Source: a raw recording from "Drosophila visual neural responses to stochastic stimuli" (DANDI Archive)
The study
The authors image neurons of the motion-detection circuit in the optic lobe of living fruit flies viewing visual stimuli, and alter ion channel expression in single cell types to ask how input timing sets the speed tuning of motion detection. T4 (light edges) and T5 (dark edges) are the direction-selective cells; the amacrine cell CT1 is one inhibitory input to T4.

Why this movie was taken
It is one of many recordings made to measure the activity of individual cell types, in control flies and in flies with RNAi against the calcium channel cacophony in CT1. Here CT1 in a female fly expresses GCaMP6f (brighter when calcium rises), filmed by two-photon microscopy in one fluorescence panel. The genotype is uncertain: the file is stored under two conflicting labels, CT1_GC6f_Lobula and CT1_GC6f_cacRNAi. The stimulus shown during the clip is not stored. The clip is an excerpt (raw frames 1087-1866 of 11577), 4 raw frames averaged per frame, about 0.31 s apart, 0 to 59.69 s assuming 13 Hz (a series header says 3 Hz, taken to be an error). Frames appear already motion-corrected, which can leave black margins and jumps; bleaching is not corrected. Contrast is fixed. Stripes or uniform flicker are probably stray stimulus light. Scale and orientation are unknown.

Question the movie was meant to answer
How does calcium in CT1 vary over time and between places during a visual stimulation session?

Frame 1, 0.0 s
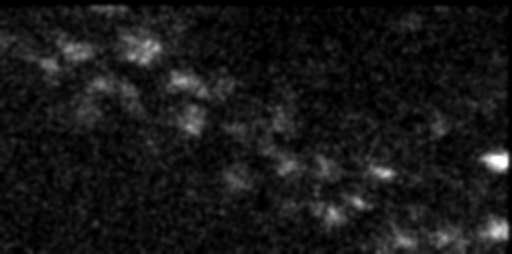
CT1 is a single giant GABA-releasing amacrine cell on each side of the fly brain. From other work, it sends a small terminal into nearly every column of medulla layer 10 and lobula layer 1, where it contacts T4 and T5 dendrites. The thin neurites joining the terminals isolate them electrically, so each can behave almost like a local neuron, following its own column's input: mainly brightening in the medulla and darkening in the lobula. Depolarisation opens voltage-gated calcium channels such as cacophony, and the calcium entering drives GABA release while raising GCaMP6f fluorescence. The recording asks whether terminals rise together or separately during stimulation; if this is the RNAi fly, channel loss could weaken or slow those rises, but the conflicting labels leave that open.

Here CT1 shows discrete GCaMP6f patches strung along a slanting band, probably columnar terminals crossing a neuropil layer; which neuropil is not certain. Their levels differ: most are dim, while one terminal at the band's far end, cut by the field edge, is much brighter than its neighbours. That could mean high local calcium, but also more indicator or better focus. One frame cannot separate these, nor resting from evoked calcium; changes over time will.

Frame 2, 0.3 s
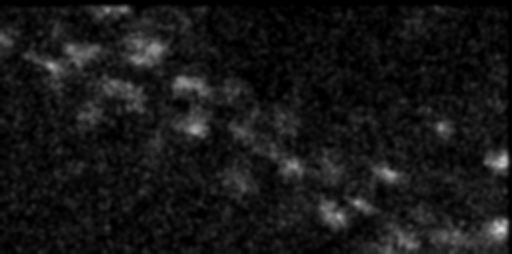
The brain tissue holding CT1 shifts over this step, and the brightest CT1 terminal, the one cut by the field edge, loses about half of its GCaMP6f signal within 0.3 s. The terminals along the whole band move together toward that edge by roughly a sixth of the bright terminal's visible length, while the edge itself hardly moves. Part of the bright core has therefore probably slid out of the field. That slide looks too small to remove half the signal, so a change of focus probably adds to it.

A real calcium fall is possible but not needed. If the terminal had been caught in a brief local rise, its channels would close as depolarisation ended, and buffering and pumps could clear a very small volume this fast. The terminal just below loses only about a tenth, and the small isolated patch nearby looks more compact and brighter, which unequal focus could also produce. Most other terminals hold their levels, so there is no cell-wide calcium change. One step cannot link the drop to a stimulus.

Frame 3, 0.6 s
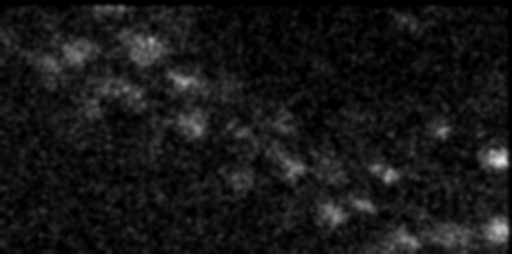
The CT1 terminal cut by the field edge regains about half of the GCaMP6f signal it lost one step ago, while the lower edge terminal stays level. A second local calcium entry is possible: GCaMP6f can rise within 0.3 s, and electrically separate terminals need not change together. However, the tissue is also moving back. The band has begun to return inward from the field edge, so some of the terminal's bright core comes back into view. Brain movement and focus explain the dip and this rebound with one cause, and calcium clearance followed by new entry needs two.

Along the rest of the band, several terminals look a little dimmer and more diffuse, and their outlines rearrange. Calcium changes spread through a terminal but would not reshape it this fast, so this is probably motion plus photon noise. No CT1-wide rise appears, and nothing here identifies a visual response.

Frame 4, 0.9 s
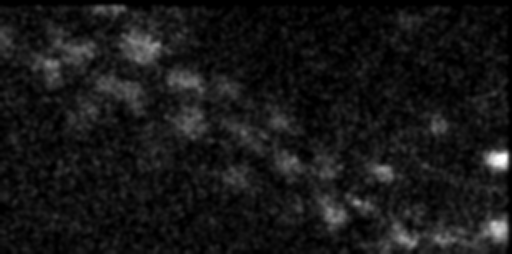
The CT1 terminal cut by the field edge brightens again, completing most of a dip and recovery over about 0.9 s, as the tissue slides back to nearly where it was at 0.0 s. Signal and position have changed together at every step so far: the terminal dimmed when the band moved out toward the field edge and has brightened as the band returned. That tracking makes a moving brain the simplest cause. Renewed calcium entry driven by this column's own inputs cannot be excluded, but nothing here requires it.

The lower edge terminal also brightens slightly, as a shared shift would predict. The small isolated terminal dims and moves slightly, and two patches of the nearest band terminal merge into one rounder patch. Those unequal changes suggest tissue distortion or a slightly different plane. The other terminals along the band show no common rise, so CT1 is not responding as a whole, and no stimulus link can be drawn.

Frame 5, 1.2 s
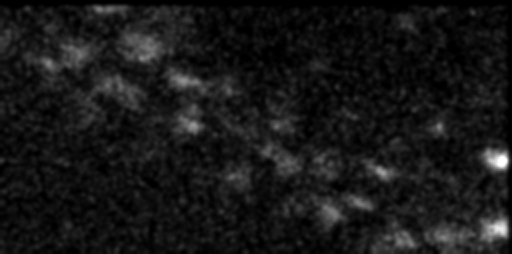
CT1 shows no clear new calcium event over this step. The brightest edge terminal stays near its recovered level, so its calcium, if that is what the signal reports, is being held up rather than cleared. Steady input from its column could do this, balancing entry through voltage-gated channels against extrusion, but so could a high resting level or dense indicator.

Both edge terminals now reach slightly further into the field and the lower one is a little brighter, while the band as a whole has shifted slightly further inward. Several dim terminals along it look stretched or rearranged without a shared gain in signal. That pattern fits small tissue movement and photon noise better than calcium entry. The small isolated terminal stays faint. What persists is the difference between terminals, which alone cannot show that they are responding independently.

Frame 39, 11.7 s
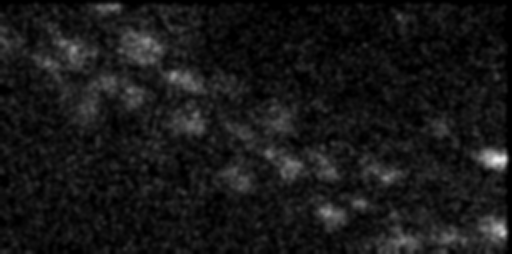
CT1's brightest edge terminal ends this interval with about the same total GCaMP6f signal as at 1.2 s, only less concentrated, so its calcium has not settled to a lower level. In between it repeatedly dims and recovers, about every 1.3 s, losing up to half its signal. The terminals along the band shift back and forth at the same rhythm: the edge terminal dims when the tissue moves out toward the field edge and brightens when it moves back. The fall just after 10.5 s is one of these dips, a loss of almost 40% followed by partial recovery within 0.3 s.

A rhythm shared by the position of the tissue is not something calcium in one terminal could make. Regular body movements of the living fly, such as pumping in the head, are a likely source, though none is visible here. The lower edge terminal shares the rhythm weakly and ends dimmer than at 1.2 s. Terminals along the band keep similar average levels, so no CT1-wide calcium change appears, and small local ones would be hard to see beneath the movement.

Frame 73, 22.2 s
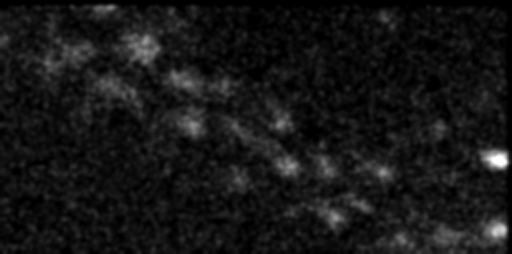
CT1's brightest edge terminal holds its average GCaMP6f level over these ten seconds, dimming and recovering about every 1.3 s with the shifting tissue, so no renewed calcium entry is needed to explain its bright core at 22.2 s. Its total signal is within about 5% of that at 11.7 s. It is longest and brightest at 20.6 to 20.9 s, then shrinks by 21.2 s as the tissue slides outward while the field's edge stays put, and recovers by 22.2 s.

At 21.8 s a thin process appears to run from this terminal toward the small isolated one, probably a linking neurite passing briefly through focus.

Slower changes appear in the band. Two neighbouring terminals dim until about 15 s, then brighten by about a quarter by 18 to 19 s and fade again. Local calcium could rise and fall over seconds like this, but the motion-corrected frame is displaced most at about the same time, so a focus change is as likely. CT1 shows no cell-wide calcium rise, and no tie to a stimulus can be drawn.

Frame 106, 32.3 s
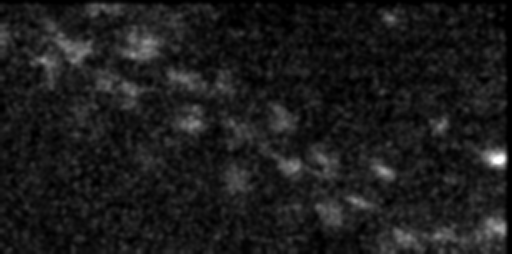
CT1 keeps the same pattern of terminal calcium even though the light reaching the detector changes: at 28.9 s the background outside the cell steps up within about 0.3 s and stays up, by roughly a seventh of a typical terminal's signal. Such a uniform step is probably stray stimulus light, so the fly's visual display may have brightened. Measured above that background, the band's terminals show no shared transient and change by only about 2% on average over the next four seconds. Either the new light drove no strong calcium change in these columns, or the response was too small or local to stand out. Single terminals drift up or down by 10 to 15%, but they do so at other times too.

The brightest edge terminal keeps its 1.3 s rhythm of movement around a high baseline, from tonic calcium entry or more indicator, and the step does not alter it. The lower edge terminal is dimmer and more diffuse than at 22.2 s, which fits defocus as well as less calcium. Near the band's other end, one terminal became a thin, bright hook at 31.1 s and mostly reverted within 0.3 s, probably a fine process or motion.

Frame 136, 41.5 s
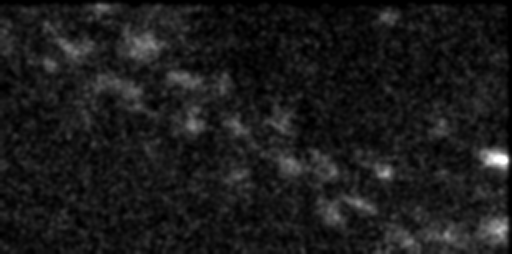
Some CT1 terminals brighten locally in this interval: from about 34.5 to 38.5 s, a terminal in the broad far end of the band gains about a fifth and a larger neighbour about a tenth, then both return by 39 to 43 s. Local calcium entry over seconds would look like this, and it coincides with flicker of the background light, probably from the stimulus. The gain is confined to terminals, so stray light alone does not explain it. However, a few terminals elsewhere fade slightly at the same time, as a tilt through focus would cause, and background flicker and terminal signal do not track each other frame by frame. It is a candidate response, no more.

The brightest edge terminal is back at its high level at 41.5 s. Its dip at 40.6 s is one more turn of the 1.3 s movement rhythm: the whole band has slid outward at that moment, although the field's edge has not moved in. The lower edge terminal is close to its level at 32.3 s. Across CT1 as a whole there is no rise or fall beyond a slow drift.

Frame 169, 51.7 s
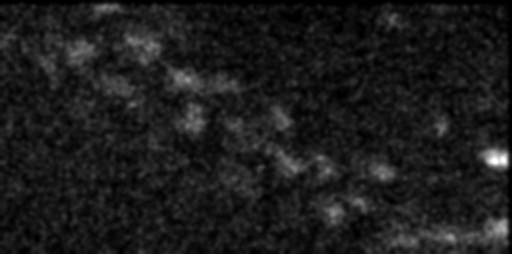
CT1 shows no lasting change in terminal calcium over these ten seconds beyond a slow fading. The brightest edge terminal is back at its high level and the band keeps its pattern, so tonic calcium entry or dense indicator still explains the differences better than evoked responses do. The background light goes on flickering between about 44 and 49 s, without a shared rise or fall of the terminals.

The bright terminal shrinks and loses almost half its signal between 50.5 and 50.8 s, then recovers by 51.7 s. The field's edge does not move, but the whole band slides outward at that moment, carrying part of the terminal out of view. As it dims, its nearest band neighbour and a pair of terminals further along become more compact and brighter, then soften again. The neighbour has tended to sharpen whenever the bright terminal shrinks, in step with the tissue's 1.3 s rhythm. Opposite local calcium changes are possible, but a brain that tilts or shifts through focus is simpler.

The row beside the lower edge terminal now looks more continuous, perhaps because linking neurites are in focus, though noise could do the same.

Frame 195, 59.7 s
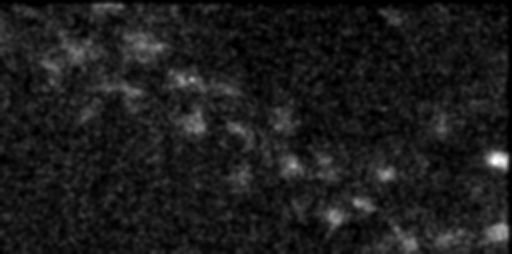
CT1 ends the minute with the same uneven terminal calcium, and no sudden rise or fall has spread through the cell. The terminals along the band have faded slowly and together, to about 12% below their level in the first ten seconds, and the bright edge terminal by a similar amount. A fade so gradual and shared fits bleaching or slow focus drift better than falling calcium. The edge terminal is still far above the rest, so a high baseline from tonic calcium entry or dense indicator remains the best guess.

At 54.5 s a thin curved process runs from the bright terminal toward the small isolated one, as it appeared to at 21.8 s. It is probably a neurite linking them that only briefly enters focus. Thin threads beside the pair and in the lower row at 59.7 s are probably similar.

Over the last 0.6 s the bright terminal shortens from a tailed shape to a compact one, while its nearest neighbour and the pair sharpen and brighten, as at 50.5 to 50.8 s. The tissue's rhythmic movement is the likely cause, although opposite calcium changes in separate columns cannot be excluded. The lower row is broken into patches again, so its continuity at 51.7 s was temporary.

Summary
CT1 is one giant GABA-releasing amacrine cell. From other work, its terminals sit in individual columns and are electrically isolated by thin neurites, so each can follow local input. Depolarisation opens calcium channels such as cacophony, raising GCaMP6f fluorescence and driving GABA release onto T4 and T5.

Here, patches that are probably columnar terminals kept nearly the same uneven pattern from 0 to 59.7 s. Most stayed dim. One terminal cut by the field edge stayed far brighter, and dipped and recovered about every 1.3 s throughout. The whole band shifted back and forth at the same rhythm, so these dips, including those at 0.3 and 10.8 s, are mainly brain movement and not calcium being cleared. At 28.9 s the background light stepped up and later flickered, probably from the stimulus display, but the terminals showed no shared response. Several terminals changed slowly and separately by 10 to 25% over seconds, most clearly at the band's broad end from 34.5 to 38.5 s. The band also faded together by about 12% over the minute, as bleaching or focus drift would cause. The kymograph's flashes near 20 to 21 and 35 s are not safe calcium events, because its line lies on the shifting field edge.

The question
The movie answers it partly. Between places, GCaMP6f signal differs strongly and stably: the bright edge terminal exceeds the band all through. Without a baseline measurement, this could be calcium, indicator amount or focus. Over time, CT1 shows no cell-wide event. Averaged over the band, the change across the light step is about 2%, within the usual drift. In another fly of the dataset, with cacophony RNAi in CT1, terminals rose by 10 to 40% within about 0.6 s at most of its light steps, so such responses can be seen in recordings like this; those steps were about eight times larger, so the absence here is weak evidence. The best candidates for local calcium change are the slow ones, above all at 34.5 to 38.5 s, but focus is not excluded. With stimulus identity missing and the genotype uncertain, the movie cannot establish visual responses, independent columns or an effect of cacophony loss.

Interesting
1. One terminal stays much brighter than its neighbours. It could be tonically depolarised, releasing GABA continuously, or be a thicker part of CT1. I am confident of the difference, not its cause. A co-expressed red reference dye, a wider field and calcium channel block would separate these.

2. The tissue moves with a period of about 1.3 s, and the bright terminal dims as it slides outward while its nearest neighbour tends to sharpen. I am confident that movement drives most of this. Its source is unknown; pumping movements of the head are a guess. Two control recordings lacked this rhythm. Filming the head while imaging fast volumes with a calcium-insensitive marker would tell.

3. Two terminals at the broad end brighten by about a fifth and a tenth while the background light flickers, from 34.5 to 38.5 s. This could be a local visual response (low confidence), since a tilt through focus would also do it. Repeating the stimulus and averaging would decide.

4. A thin process joins the bright terminal toward the small isolated one at 21.8 and 54.5 s. It is probably a linking neurite (moderate confidence), the kind of thin path thought to isolate terminals. A membrane-labelled image stack would show it; stimulating single columns would test whether calcium crosses it.

